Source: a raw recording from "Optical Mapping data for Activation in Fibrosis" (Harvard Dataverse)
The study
Voltage-dye optical mapping of paced atria from 7 animals (3 control, 4 with a history of persistent atrial fibrillation), each paced from four sites, to record electrical activation in control and diseased hearts.

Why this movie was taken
It is one recording of that collection: control animal G19008, paced from the "right" electrode (pulmonary-vein side; may not match the screen side). It shows the epicardium of the left atrial roof of an isolated, perfused goat heart, with di-4-ANEPPS (voltage dye) and blebbistatin (suppresses contraction). Left: raw fluorescence. Right: same field, -dF/F against the first 40 ms, brighter = depolarised, black -0.4% to white 3.8%, Gaussian-smoothed (1 camera pixel, 1.4 ms). Fixed contrast; dim areas are noisy; drift and motion are uncorrected. Field 17 x 17 mm, 85 µm per camera pixel, enlarged 2x. 500 frames, 2.00 ms each: a 1 s excerpt (1.600-2.600 s) of a 6 s recording. Pacing: regular S1 train every 500-600 ms, then one premature S2. Stimulus instants are not given; authors' analysis windows from movie start: last S1 beat 50-150 ms, S2 beat 202-290 ms (listed coupling 160 ms, unverified).

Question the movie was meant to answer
When, where and in what pattern does the tissue depolarise and recover around the regular and premature paced beats?

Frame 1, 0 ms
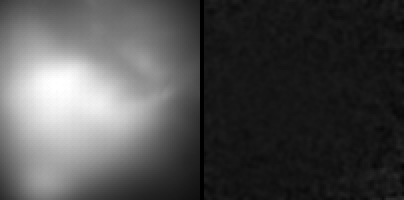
The left atrial roof is a thin sheet of muscle whose myocytes are coupled by gap junctions, most densely at their ends, so current generally spreads faster along bundles than across them. When a paced cell reaches threshold, sodium channels open and depolarise it within a millisecond or so, and current passing into its neighbours carries the wave onward. Calcium current then holds the plateau, and potassium currents restore rest. Until enough sodium channels recover from inactivation, the tissue is refractory. Regular S1 beats should meet rested muscle, while the premature S2 tests whether cells that have only just recovered, or not quite, can still conduct. This control heart shows how healthy atrium handles that challenge. Di-4-ANEPPS in the membranes reports voltage, and blebbistatin uncouples contraction from excitation, so the muscle can fire while barely moving.

For now the myocytes are probably in diastole, polarised and excitable, waiting for the last S1: the voltage map is uniformly near zero, with no front or recovering patch. Because zero is defined by these first 40 ms, that flatness alone cannot prove rest, but it fits an S1 window opening at 50 ms. The uneven raw fluorescence reflects dye, illumination and surface curvature, not voltage; the dim margins will give the least reliable signals.

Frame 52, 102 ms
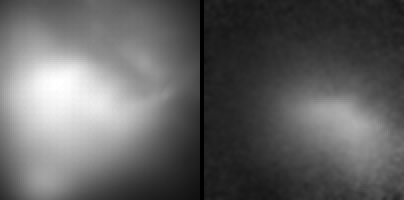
The last regular S1 beat has captured: myocytes that stayed at baseline until about 90 ms have fired by 102 ms, forming one elongated depolarised patch roughly 11 by 6 mm in the right-lower part of the mapped roof. A baseline held that long and then broken this abruptly supports the earlier reading of rested, excitable muscle, with sodium channels available to drive the upstroke.

Most of the roof has still to depolarise, so the wave is caught early. The first cells rise at 92-96 ms about 3 mm inside the nearby margin, which argues against simple entry across that edge. A paced site close by, or breakthrough from deeper muscle, both remain possible. Activation then covers about 3 mm in little more than 1 ms, an apparent speed above 2 m/s and too fast for spread along the surface. The wave therefore probably reaches much of this patch from below almost at once, with scattered light and averaging over depth adding to the effect. The steeper upper-right flank, near the fold, may mark slower crossing there, or only that blurring.

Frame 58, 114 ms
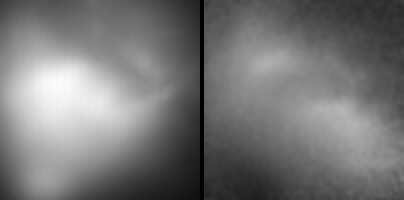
The last S1 wave is crossing the roof from the early lower-right patch toward the upper left. Myocytes there go from near baseline to clearly depolarised in about 12 ms, while those in the lower-left and upper-right corners lag. The leading edge covers roughly 6-7 mm, an apparent 0.5-0.6 m/s, as expected of well-coupled, rested atrium. The spread continues roughly along the patch's long axis, which supports bundle-guided conduction, although fibre direction is not visible here.

A second maximum emerges from about 108 ms, some 6-7 mm from the first. Since the tissue between was already rising, one continuous wave is the simplest reading. The maximum may reflect larger local dye signal or a more complete upstroke through the wall's thickness. A breakthrough from deeper muscle is possible but unproven, because a higher signal need not mean earlier activation. The early patch stays depolarised, so its cells have not yet recovered appreciably.

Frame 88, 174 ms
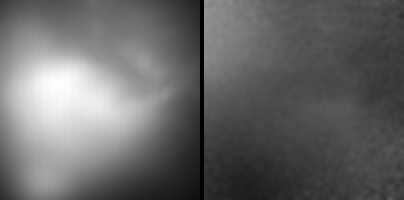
The last S1 wave finishes crossing the roof, and the muscle moves into repolarisation. The upper-left myocytes depolarise strongly by 124 ms and peak at about 128-132 ms, when the early lower-right patch is already fading. The 114 ms maximum now looks like the near edge of this late, high-signal region, which favours one continuous wave over a separate breakthrough. Its greater brightness need not mean a larger action potential, because dye response, averaging over depth and motion all affect the signal.

The decline is gradual, with no long flat plateau, as in typical atrial action potentials: calcium current is probably waning as potassium currents gain. Recovery follows activation order even when each site is scaled to its own amplitude, with half-recovery near 166 ms in the early patch and 176 ms in the upper left. That 10 ms spread is half the 20 ms spread of activation, because the early cells stay depolarised longer (about 68 against 60 ms at half height). By 174 ms cells still hold a third to a half of their depolarisation, so sodium channels are probably recovering unevenly. A premature S2 soon would meet this shallow gradient. The lower-left corner showed only a weak response throughout.

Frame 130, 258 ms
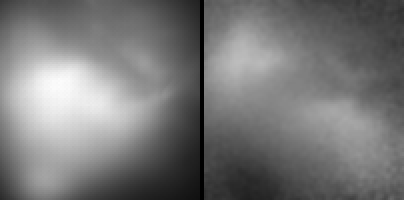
The roof finishes repolarising, then the premature S2 captures and propagates. Potassium currents bring even the late upper-left myocytes to within about 10-15% of rest by 230 ms. The voltage gradient I expected S2 to meet has therefore largely gone, although sodium-channel recovery may still be incomplete.

A faint rise at the lower right at 230 ms reaches half height by 234 ms, 138 ms after S1 there, and becomes a strong elongated patch by 244 ms. Inner upper-left cells fire at about 255 ms. The same route takes about 20 ms against 16-17 ms for S1, and the signal is some 20% smaller, so the muscle conducts without block but somewhat more slowly. Incomplete recovery of sodium channels is the likely reason.

The local interval of 138 ms is 22 ms shorter than the listed 160 ms. In two other control hearts the visible interval matched the listed coupling within about 5 ms, so this wave may not be the listed stimulus. The steep upper-right flank, second maximum and weak lower-left response all recur, pointing to stable features of tissue or optical signal, rather than a new path created by prematurity.

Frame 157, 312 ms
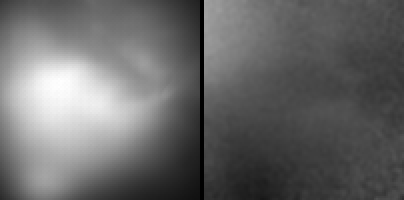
The presumed S2 wave completes its crossing and the roof repolarises. Outer upper-left myocytes fire near 260 ms and peak at about 268-276 ms, and the high-signal region extends to the corner, as it did in S1. The crossing from the lower right takes about 25 ms, against 20 ms for S1. The interval between the two waves accordingly stretches from 138 ms at the lower right to 143 ms in the upper left. This modest delay fits muscle whose sodium channels have not fully recovered.

The lower-right patch is already fading at 268 ms and is near half height by 298 ms, while the upper left is still clearly raised at 312 ms. Recovery again follows activation, probably as calcium current wanes and potassium currents dominate. The S2 action potential is shorter, about 60 ms at half height against 66 ms for S1, as expected when a beat follows a brief rest.

No renewed front follows into the recovering lower right, so nothing so far suggests immediate re-entry within this field.

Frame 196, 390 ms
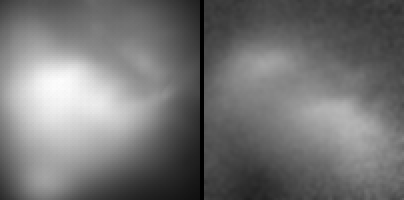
The roof returns toward rest after S2, then fires a third time, which the stated protocol of a single premature S2 does not explain. By 364 ms the upper-left myocytes keep only about 16% of their depolarisation. At 376 ms a small patch, about 5 by 3 mm, depolarises at the lower right just inside the field. The second maximum, 9-10 mm away, fires about 10 ms later, an apparent 0.9-1 m/s. This beat therefore crosses faster than S2 and much as S1 did. Sodium channels have evidently recovered, helped by a slightly longer rest at the lower right; more nearly simultaneous arrival from deeper muscle could also raise the apparent speed.

The third wave follows S2 by 142 ms at the lower right and about 139 ms at the second maximum. The local onset favours a nearby pacing site or a breakthrough from deeper muscle over entry across the margin, though signals there are dim. The repeated route fits another captured stimulus, but ectopic firing or re-entry through unseen muscle remain possible. No surface wave bridges the quiet interval. My 312 ms note therefore argued only against immediate re-entry within this field; it could not rule out a further beat.

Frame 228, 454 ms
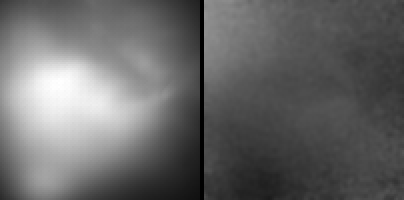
The third wave finishes crossing the roof and the muscle begins to repolarise, with no sign of block. Upper-left myocytes, still near baseline at 390 ms, are strongly depolarised by 400 ms and stay near their maximum until about 412 ms, while the lower-right patch fades first. The whole crossing takes about 19-20 ms. Potassium currents probably then outweigh the waning calcium current. By 454 ms repolarisation is still well short of complete: the lower right keeps about a third of its depolarisation and the upper left about half, so recovery again follows activation.

The upper left now peaks roughly 135 ms after its S2 maximum, and the lower right fired 138 and 142 ms apart. Three nearly evenly spaced beats along one route suggest a fairly steady fast driver, which could be rapid stimulation, a regular ectopic focus or re-entry through unseen muscle. The movie cannot separate these, and it leaves the "S1" and "S2" labels provisional. If the driver persists, the lower right should fire again near 515-520 ms. No fourth front is visible yet.

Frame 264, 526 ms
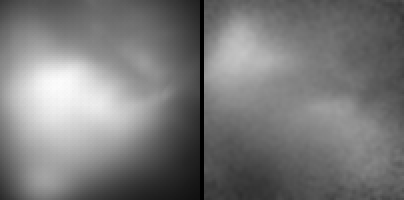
The roof is excited a fourth time before it has fully recovered, and conduction now slows. The upper left still holds about 20-25% of its depolarisation at 478-490 ms, and the lower right about 17%. The lower right then fires at about 494 ms, only 118 ms after the third beat and earlier than I predicted. The patch stays small: activation needs about 10-18 ms to cover the first 3 mm, roughly 0.2-0.3 m/s, where the third beat took 3-4 ms. The second maximum fires at 514-515 ms and the upper left near 526 ms, about 15 mm from the origin, an overall 0.47 m/s with no block.

The signal is about 30% smaller than in S1, and the upstroke beside the origin lasts about 15 ms instead of 5-7 ms. In mouse hearts, optical upstrokes lengthen when local conduction slows (PMC6798176). Too few recovered sodium channels around a small early source would explain all three changes.

The interval is 118 ms at the lower right but 128-130 ms beyond it, so the slowing near the origin absorbs the prematurity. No surface wave returns between beats, so the stable onset still fits pacing, a focus or unseen re-entry.

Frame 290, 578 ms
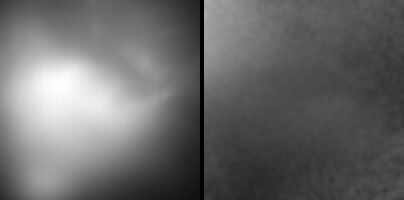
The fourth wave completes its slow crossing, and the roof repolarises. At 526 ms the front had reached only the inner part of the upper left. The outermost myocytes fire at about 529 ms, and the region peaks at about 534-544 ms, with no sign of block. The crossing takes 32 ms, against 19-20 ms for the third wave, which confirms the slowing. The upper left therefore sees an interval of about 130 ms, close to earlier spacings, although the lower right was excited after only 118 ms.

The action potential is also shorter, about 56 ms at half height against 59 ms in the third beat and 66 ms in S1, as expected after a briefer rest. At 578 ms the lower right keeps about a third of its depolarisation and the upper left more than half. Recovery again follows activation, probably as potassium currents overtake waning calcium current.

No front returns to the lower right. At recent intervals it should fire again between about 612 and 637 ms, though that would not distinguish pacing, a focus or unseen re-entry.

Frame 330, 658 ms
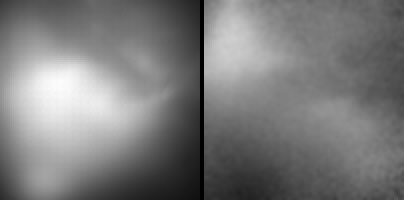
The roof repolarises partly after the fourth beat and fires a fifth time along the same route, again slowly. Upper-left myocytes fade to about 20-30% of their depolarisation by 604-618 ms, probably as potassium currents act. The raised level at 578 ms falls too, so much of it was unfinished recovery; part of the remainder may be drift.

A small patch appears at the lower right at 618 ms, reaches half height near 621 ms, 126 ms after the fourth beat, and is strong by 632 ms. The second maximum fires about 18 ms after the origin and the outer upper left about 33 ms after it, an overall 0.45 m/s, while the early patch starts to fade. The third beat needed about 10 and 19 ms. The signal is again about 30% smaller than in S1.

This is real slowing, probably because many sodium channels have not recovered after so short a rest. Beside the origin the delay is milder than in the fourth beat, at 5-8 ms over the first 3 mm, but the rest of the route is slower. The onset supports a fast, somewhat irregular driver at 118-142 ms, but still not any one mechanism. Conduction does not visibly fail.

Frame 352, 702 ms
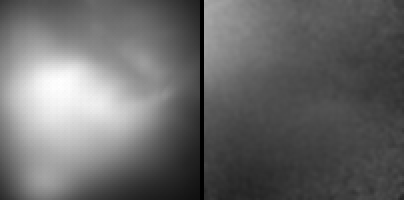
The fifth wave finishes crossing the roof without visible block, and the muscle turns to repolarisation. At 658 ms the outermost upper-left myocytes lagged behind their inner neighbours; by 666 ms they too have fired, and the region peaks at about 666-672 ms. Recovery is slower than activation: over the next 30 ms the depolarised area fades and shrinks toward the upper-left corner, where cells fired last, probably as potassium currents overtake waning calcium current. The lower right falls below half its S1 height by about 688 ms.

The upper left peaks about 128-130 ms after its fourth-beat maximum, and the lower right fired 126 ms after its own. This near-equal spacing does not mean that conduction has recovered. The fourth and fifth waves are both slow, so the same delay of about 32-33 ms is repeated.

At 702 ms the upper left still holds more than half of its depolarisation, and no new front has appeared. If the driver persists, the lower right should fire again near 740-760 ms.

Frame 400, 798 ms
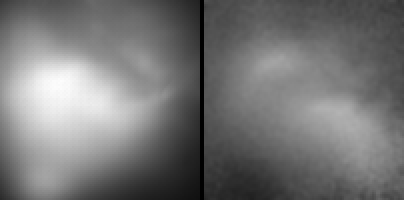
The roof recovers after the fifth beat and fires a sixth time along the same route, but later than I predicted. Upper-left myocytes fade until about 750 ms, and by 766 ms the whole roof is nearer rest than before the fourth and fifth beats. The extra time probably let potassium currents take repolarisation further and more sodium channels recover.

The lower right fires at about 778 ms, 157 ms after the fifth beat, and the wave reaches the second maximum some 15 ms later, an apparent 0.6-0.65 m/s. That is faster than the fifth beat, which needed 18 ms, but still slower than S1's 10 ms. The signal also regains part of its height, to about 84-89% of S1 around the origin. Conduction and excitability therefore improve with the longer rest, as sodium-channel recovery would predict. The far upper left has yet to fire.

The delay is already present where the wave first appears, so it arises before the visible route. A skipped beat would have left about 250 ms. I should therefore drop "steady" driver: rigidly constant pacing with constant capture delay now fits less well. A changed stimulus interval, a variable focus or slower unseen re-entry all remain possible.

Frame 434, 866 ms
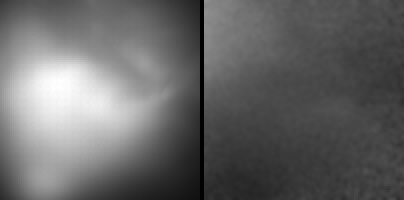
The sixth wave finishes crossing the roof without visible block, and the muscle repolarises. Upper-left myocytes, near rest at 798 ms, are strongly depolarised by 810 ms, and the outermost cells follow by about 815 ms. The crossing takes about 27 ms, against 33 ms for the fifth wave, so the longer rest has partly restored conduction. The lower right fades first. By 866 ms it keeps about a third of its depolarisation and the late-firing upper left nearly half, so recovery is well under way but incomplete.

The interval is 157 ms at the lower right and 150 ms in the upper left. The extra delay therefore enters from upstream, and faster conduction across the roof takes back about 7 ms of it. The action potential lengthens too, from about 57 to 62 ms at half height, as expected after a longer rest.

No front has re-entered the lower right by 866 ms. Onset near 900 ms would suggest a return to the earlier rhythm, whereas about 935 ms would suggest that the slower interval persists.

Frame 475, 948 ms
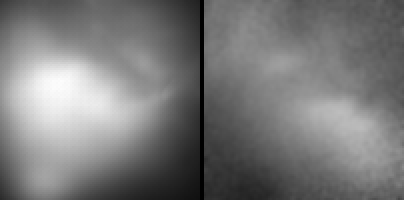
The roof returns to about the same incomplete rest as before the sixth beat, then fires a seventh time by a different surface pattern. By 920 ms the upper left is within about 16% of full rest, so potassium currents have largely restored the membrane, with more sodium channels available.

The first rise comes near the fold on the upper-right flank at about 928-934 ms, about 5 mm from the usual site. It leads the lower right by about 6 ms in its early rise; in all six earlier waves it lagged. The lower right then fires at 937 ms as a separate bright patch, and by 948 ms the second maximum and inner upper left are depolarised too. Spread from the usual origin to the upper left takes only about 13 ms, against 19-33 ms before. Such near-simultaneous firing more probably means a broad front sweeping in from the fold, or breakthrough from deeper muscle at more than one place, than faster conduction.

The lower right waited about 160 ms, but the fold and upper left only about 146-148 ms. The changed entry, together with the uneven timing, weakens my picture of one stable driver and route, favouring a shifting focus or unseen re-entry, although a different stimulus remains possible.

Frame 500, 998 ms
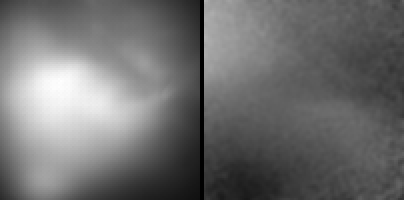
The seventh wave finishes crossing the roof without visible block, and the muscle begins to recover as the excerpt ends. Upper-left myocytes, only modestly raised at 948 ms, depolarise strongly by 956 ms, and the outermost cells follow within a few milliseconds. They are still late in the sequence, but the roof has fired in less time than in any earlier wave, consistent with the changed entry near the fold.

The upper left peaks about 146 ms after its sixth-beat maximum, so there the slower interval persists without lengthening. The lower right's longer wait therefore probably reflects the changed entry. The lower right then fades first and is half recovered by about 994 ms, while the upper left is still incompletely repolarised at 998 ms, probably as potassium currents outweigh waning calcium current.

Seven waves all conduct without visible failure and recover roughly in activation order. The two that arrive after the shortest rest are the slowest, the smallest and among the briefest, so this healthy muscle gives up speed and action-potential duration before it blocks. The changing interval and last entry favour a shifting focus or re-entry outside view, but changed stimulation cannot be excluded.

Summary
The left atrial roof is a sheet of electrically coupled myocytes. Sodium current fires each cell and gap junctions pass the wave on. Waning calcium current and rising potassium currents probably then restore rest, letting sodium channels recover. The roof was quiet until about 90 ms. The lower right, about 3 mm inside the field, then fired at about 97, 234, 377, 494, 621 and 778 ms. Each wave crossed to the upper left. A seventh wave rose first near the fold at about 930 ms, and the lower right followed at 937 ms. Local intervals there were 138, 142, 118, 126, 157 and 160 ms. The crossing took about 20, 25, 19, 32, 33 and 27 ms (overall 0.74 to 0.45 m/s); the seventh took only 13 ms because its entry had changed. The two beats after the shortest rest, the fourth and fifth, were slowest, with signals about 30% smaller than S1. No wave visibly blocked. Recovery was slower than activation and followed the same order.

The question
Largely answered for pattern. Depolarisation runs from lower right to upper left in about 20 ms for the presumed S1 (97-118 ms) and about 25 ms for the presumed S2 (234-261 ms). Half-recovery follows in the same order, at 166-176 ms and 298-314 ms. The premature wave keeps the route but conducts more slowly, with a signal 16-22% smaller and an action potential shortened from about 66 to 60 ms at half height. Which beats were paced stays uncertain. The visible coupling is 138 ms against a listed 160 ms, whereas in two other control hearts the visible and listed couplings agree within about 5 ms. Waves also continue beyond a single S2. Stimulus markers would settle this.

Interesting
1. Five waves follow the presumed S2 in a control atrium, while two other controls stay quiet for more than 600 ms after theirs. This heart's S1 action potential is also short, about 66 ms at half height against about 80 and 113 ms in those hearts, which would favour re-entry. Induced tachyarrhythmia, a rapid focus or undocumented stimulation remain possible. I am confident of the waves, not their cause. Stimulus logs, the remaining recording and wider mapping would separate these.

2. Conduction slows with prematurity. In the fourth beat the first 3 mm took about 10-18 ms, against 3-4 ms in the third, so a 118 ms interval at the origin became about 130 ms downstream. Incomplete sodium-channel recovery is the likely cause. I am confident of the slowing, less so of the cause. Graded S2 couplings would test it.

3. The interval lengthens to about 157 ms at the sixth beat, already at the first visible site, and the seventh wave first rises near the fold, which lagged in every earlier wave. A re-entrant path or focus may have shifted. I am confident of both changes, not of the mechanism. Simultaneous endocardial mapping would test it.

